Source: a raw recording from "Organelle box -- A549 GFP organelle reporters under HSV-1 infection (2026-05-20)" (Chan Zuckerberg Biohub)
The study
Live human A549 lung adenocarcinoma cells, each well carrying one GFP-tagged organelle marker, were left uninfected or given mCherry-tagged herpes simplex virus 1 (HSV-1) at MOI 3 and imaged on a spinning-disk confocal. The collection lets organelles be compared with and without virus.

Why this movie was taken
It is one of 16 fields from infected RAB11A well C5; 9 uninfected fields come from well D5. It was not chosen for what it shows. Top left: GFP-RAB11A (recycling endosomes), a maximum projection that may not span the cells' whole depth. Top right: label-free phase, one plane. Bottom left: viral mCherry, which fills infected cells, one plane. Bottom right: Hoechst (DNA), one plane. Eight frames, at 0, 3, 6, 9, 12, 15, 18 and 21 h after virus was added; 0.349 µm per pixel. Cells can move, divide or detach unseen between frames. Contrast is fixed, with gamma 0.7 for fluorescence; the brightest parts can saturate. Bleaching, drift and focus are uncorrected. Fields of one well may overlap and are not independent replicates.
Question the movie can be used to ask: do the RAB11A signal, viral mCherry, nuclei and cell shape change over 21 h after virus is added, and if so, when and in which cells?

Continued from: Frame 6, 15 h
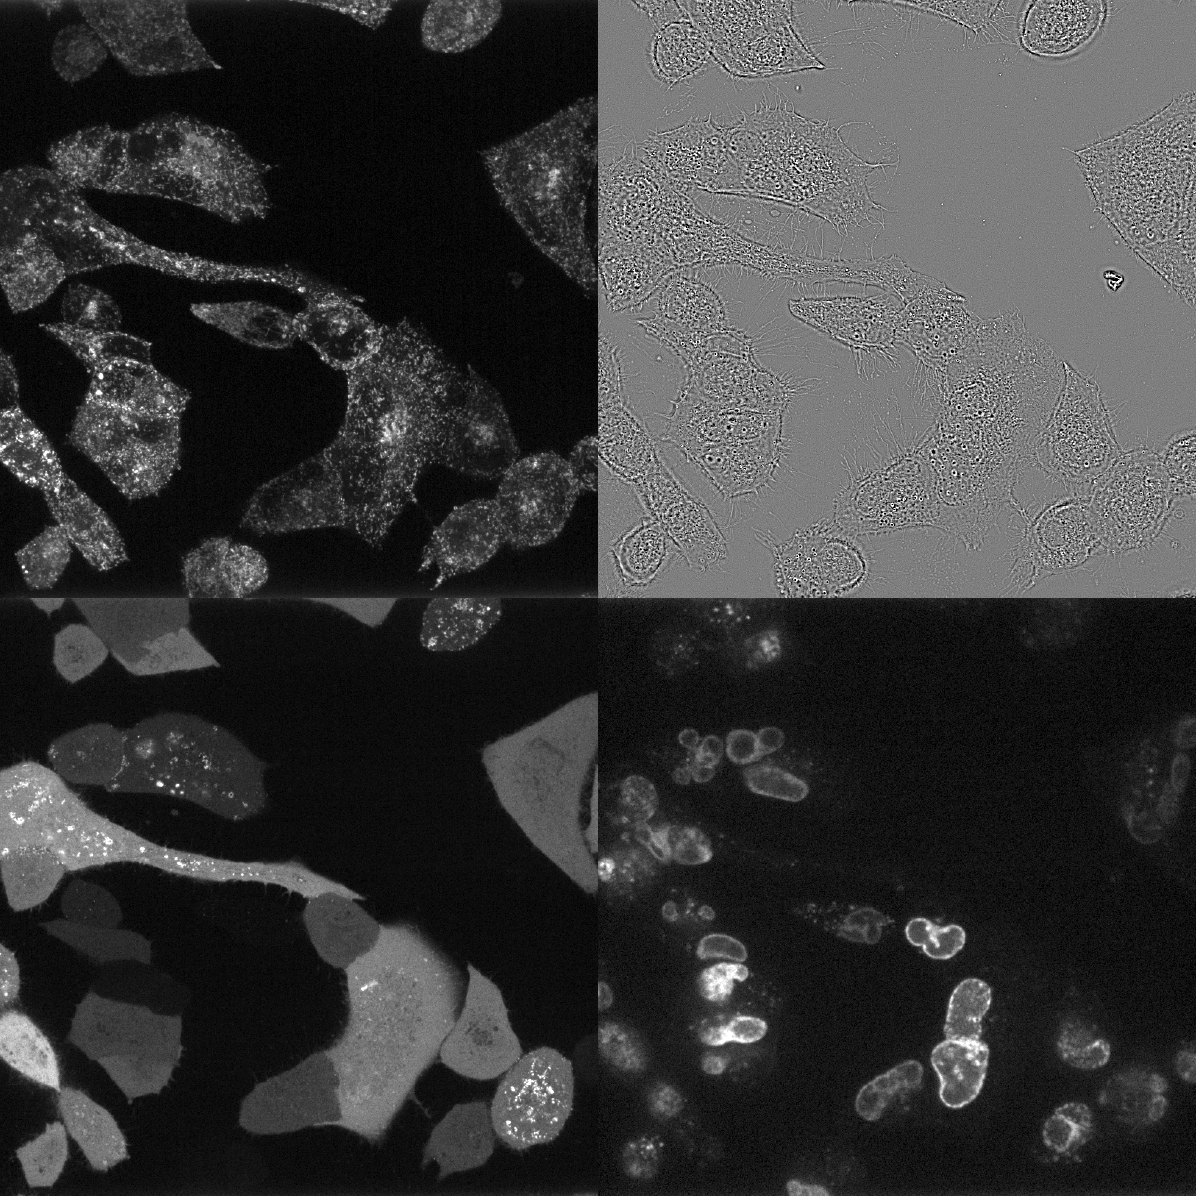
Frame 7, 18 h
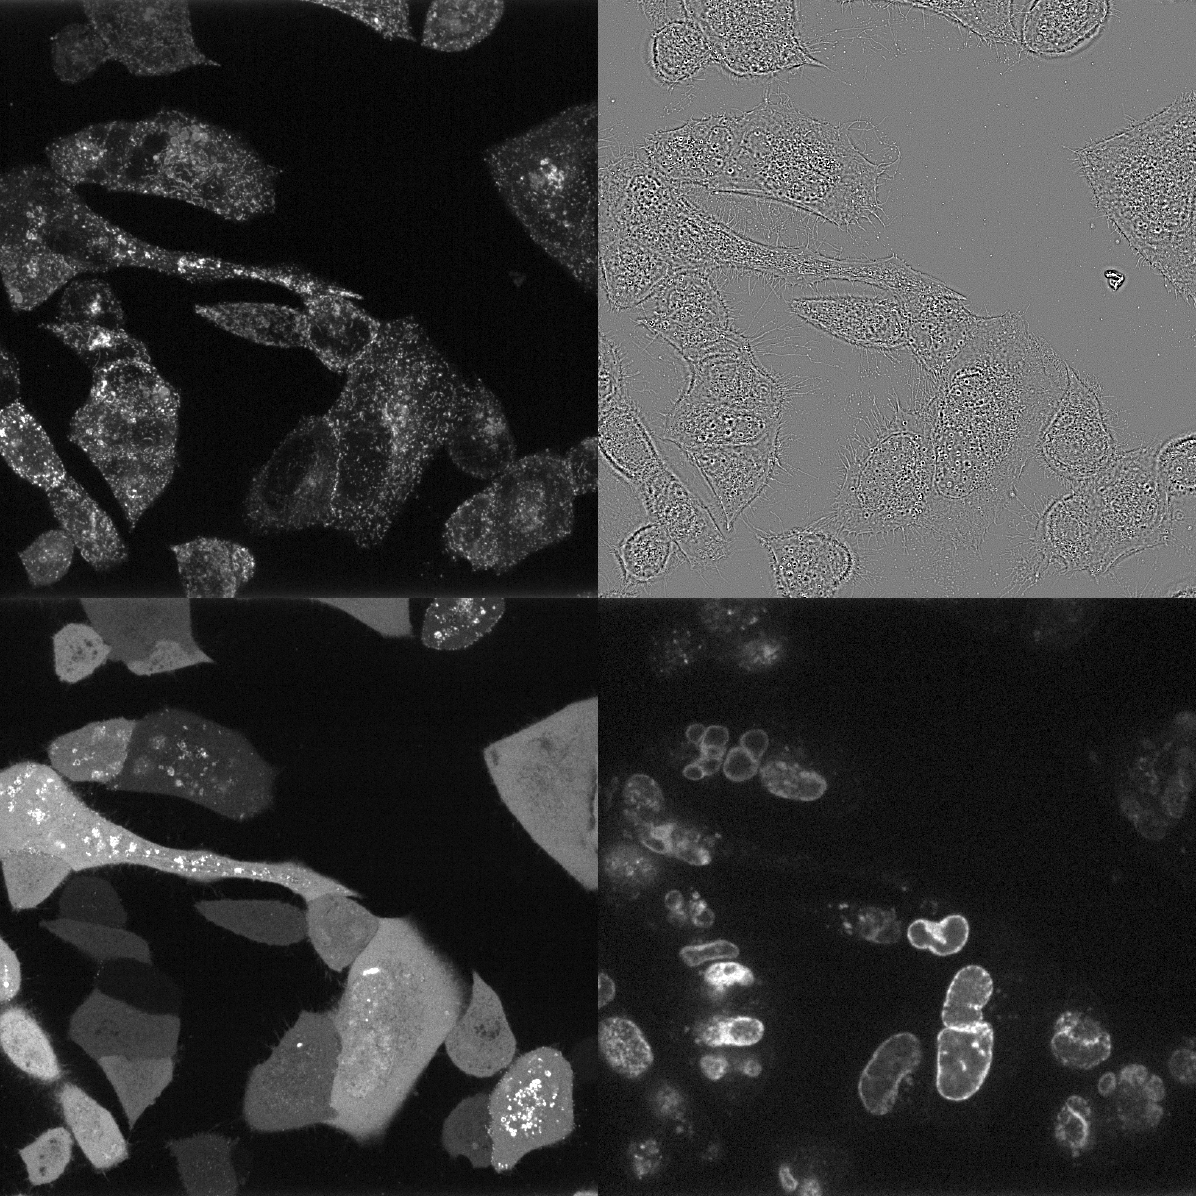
Late-onset cells are still joining the infection. The narrow spindle in the central gap, nearly dark at 15 h, now fills with mCherry, so its contraction preceded detectable reporter and could have been an early viral effect. The left cell of the upper pair brightens strongly and its fine specks give way to larger puncta, while a neighbour in the lower-left island stays almost dark.

In cells already expressing, mCherry puncta enlarge and cluster, notably along the long spindle and in the lower-right oval cell, probably as viral assemblies or lysosomes aggregate. The large cell's rod-like deposit beside its upper nucleus grows, and its nuclear region becomes granular, possibly from reporter collecting in or over the nuclei. Its lower-left neighbour spreads by roughly 45% and its patchy nucleus becomes smoother and rimmed, repeating the proposed replication-compartment sequence.

RAB11A endosomes tighten further into a central clump in the triangular cell and form bright patches in the left island, while the large cell's patch fades. Clustering therefore remains cell-specific. The oval cell spreads rather than rounding further.

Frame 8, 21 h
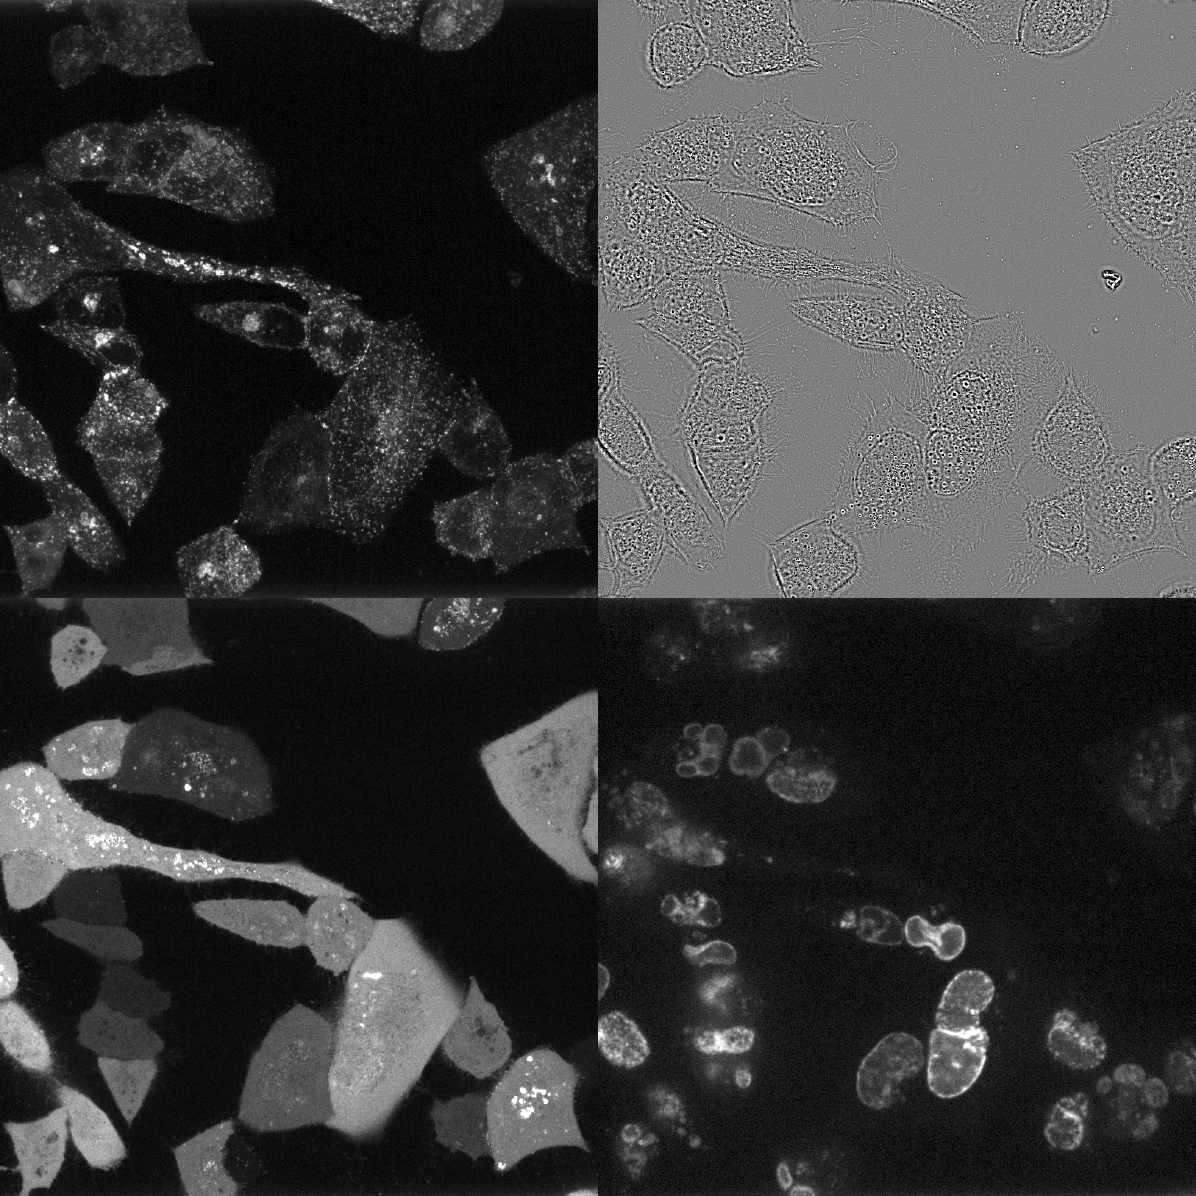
The infection remains out of step at 21 h, with late-onset cells still ramping up expression. mCherry climbs sharply in the narrow spindle of the central gap, and its nucleus, folded and speckled before, is now a smoother oval with a Hoechst-bright rim, as expected if replication compartments are expanding. RAB11A endosomes there gather into a new juxtanuclear patch, perhaps through dynein-driven clustering or altered recycling. Left-island cells with dim but definite mCherry also have bright patches, while the strongly expressing large cell keeps dispersed puncta. Clustering therefore does not track reporter level, although uninfected fields lose RAB11A clumps over the same 21 h.

The rounded cell at the long spindle's tip gains mCherry puncta, and the large cell's rod-like deposit persists. The large cell's lower-left neighbour hardly brightens, and its nucleus becomes patchier, so smoothing is again not one-way.

Dimmer cells in the lower left island contract, whereas a bright rounded cell at the lower left respreads. Even strongly expressing cells remain attached and retain mCherry, so no widespread lysis is evident by 21 h.

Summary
RAB11A recycling endosomes return internalised membrane to the cell surface. HSV-1 replicates DNA in the nucleus and, from other work, takes its envelope from recycling endocytic membranes, with RAB11 among the RABs needed (PMC8262985). At 0 h these A549 cells form flat islands with scattered RAB11A puncta, some juxtanuclear patches and one mitosis, apparently completed by 3 h. Retraction begins by 3 h and is widespread by 6 h, when mCherry first appears faintly in a few cells; cell cover falls from 67% to 39% by 21 h, while three uninfected fields spread to 90–97%. Expression strengthens from 9 to 21 h, but cells stay out of step, probably through differences in virus dose, entry time or permissiveness. Nuclei develop Hoechst-bright rims around dimmer interiors from 6 h, more of them from 12 h, consistent with replication compartments displacing host chromatin (PMC6832731); some later become patchy. mCherry specks appear at 9 h, multiply from 12 h, partly inside ring-like nuclei, and enlarge by 18 h. RAB11A endosomes end as dispersed puncta in some cells and coarse clumps in others. Strongly expressing cells remain attached at 21 h, so widespread lysis is not evident.

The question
Largely yes. mCherry is absent at 0 and 3 h, faint in a few cells at 6 h, and widespread but uneven from 12 to 21 h. Shape changes at 3–6 h, before most cells show reporter, with mixed contraction and spreading later; uninfected cells only gain cover. Strong nuclear rims appear in a few cells at 6 h and by 21 h mark 4 of 9 measurable nuclei here and 9 of 12 in a second infected field, against 1 of 111 in three uninfected fields. RAB11A shifts toward margins at 6 h, then becomes clumped or dispersed cell by cell, without tracking mCherry level; clump density rises in both infected fields and falls in uninfected ones. Hoechst dims early in both wells, so dimming alone is not viral. The contrast supports a viral cause for retraction, rims and clumping, but it rests on one infected and one uninfected well, and cell thickening, focus and bleaching are uncorrected.

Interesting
1. Nuclear rims precede strong mCherry: at 6 h in the future large cell, whose reporter is barely above background, and at 12 h in the tip cell and the upper pair. Replication compartments may form before much reporter accumulates, and granular mCherry then fills two ring centres in the upper pair. Moderate confidence; irregular nuclei existed at 0 h, but strong rims are rare in uninfected cells. Test with ICP4 or ICP8 imaging every 15 minutes, with and without a viral polymerase inhibitor.

2. RAB11A signal is locally enriched at the long spindle's mCherry puncta from 12 to 21 h, but only slightly at the oval cell's much brighter puncta from 15 h. Bleed-through alone therefore fits poorly; puncta may differ in composition, such as assembly sites versus lysosomes. Low confidence: a projection is compared with one plane. Test with matched z-stacks, single-colour controls, and capsid and LAMP1 labels.

3. Retraction precedes detectable reporter across the islands by 6 h and is absent from uninfected fields. It could be an early viral effect, a secreted signal or something else in the inoculum. The timing is clear, the agent is not. Compare UV-inactivated virus, virus-free inoculum and conditioned medium.

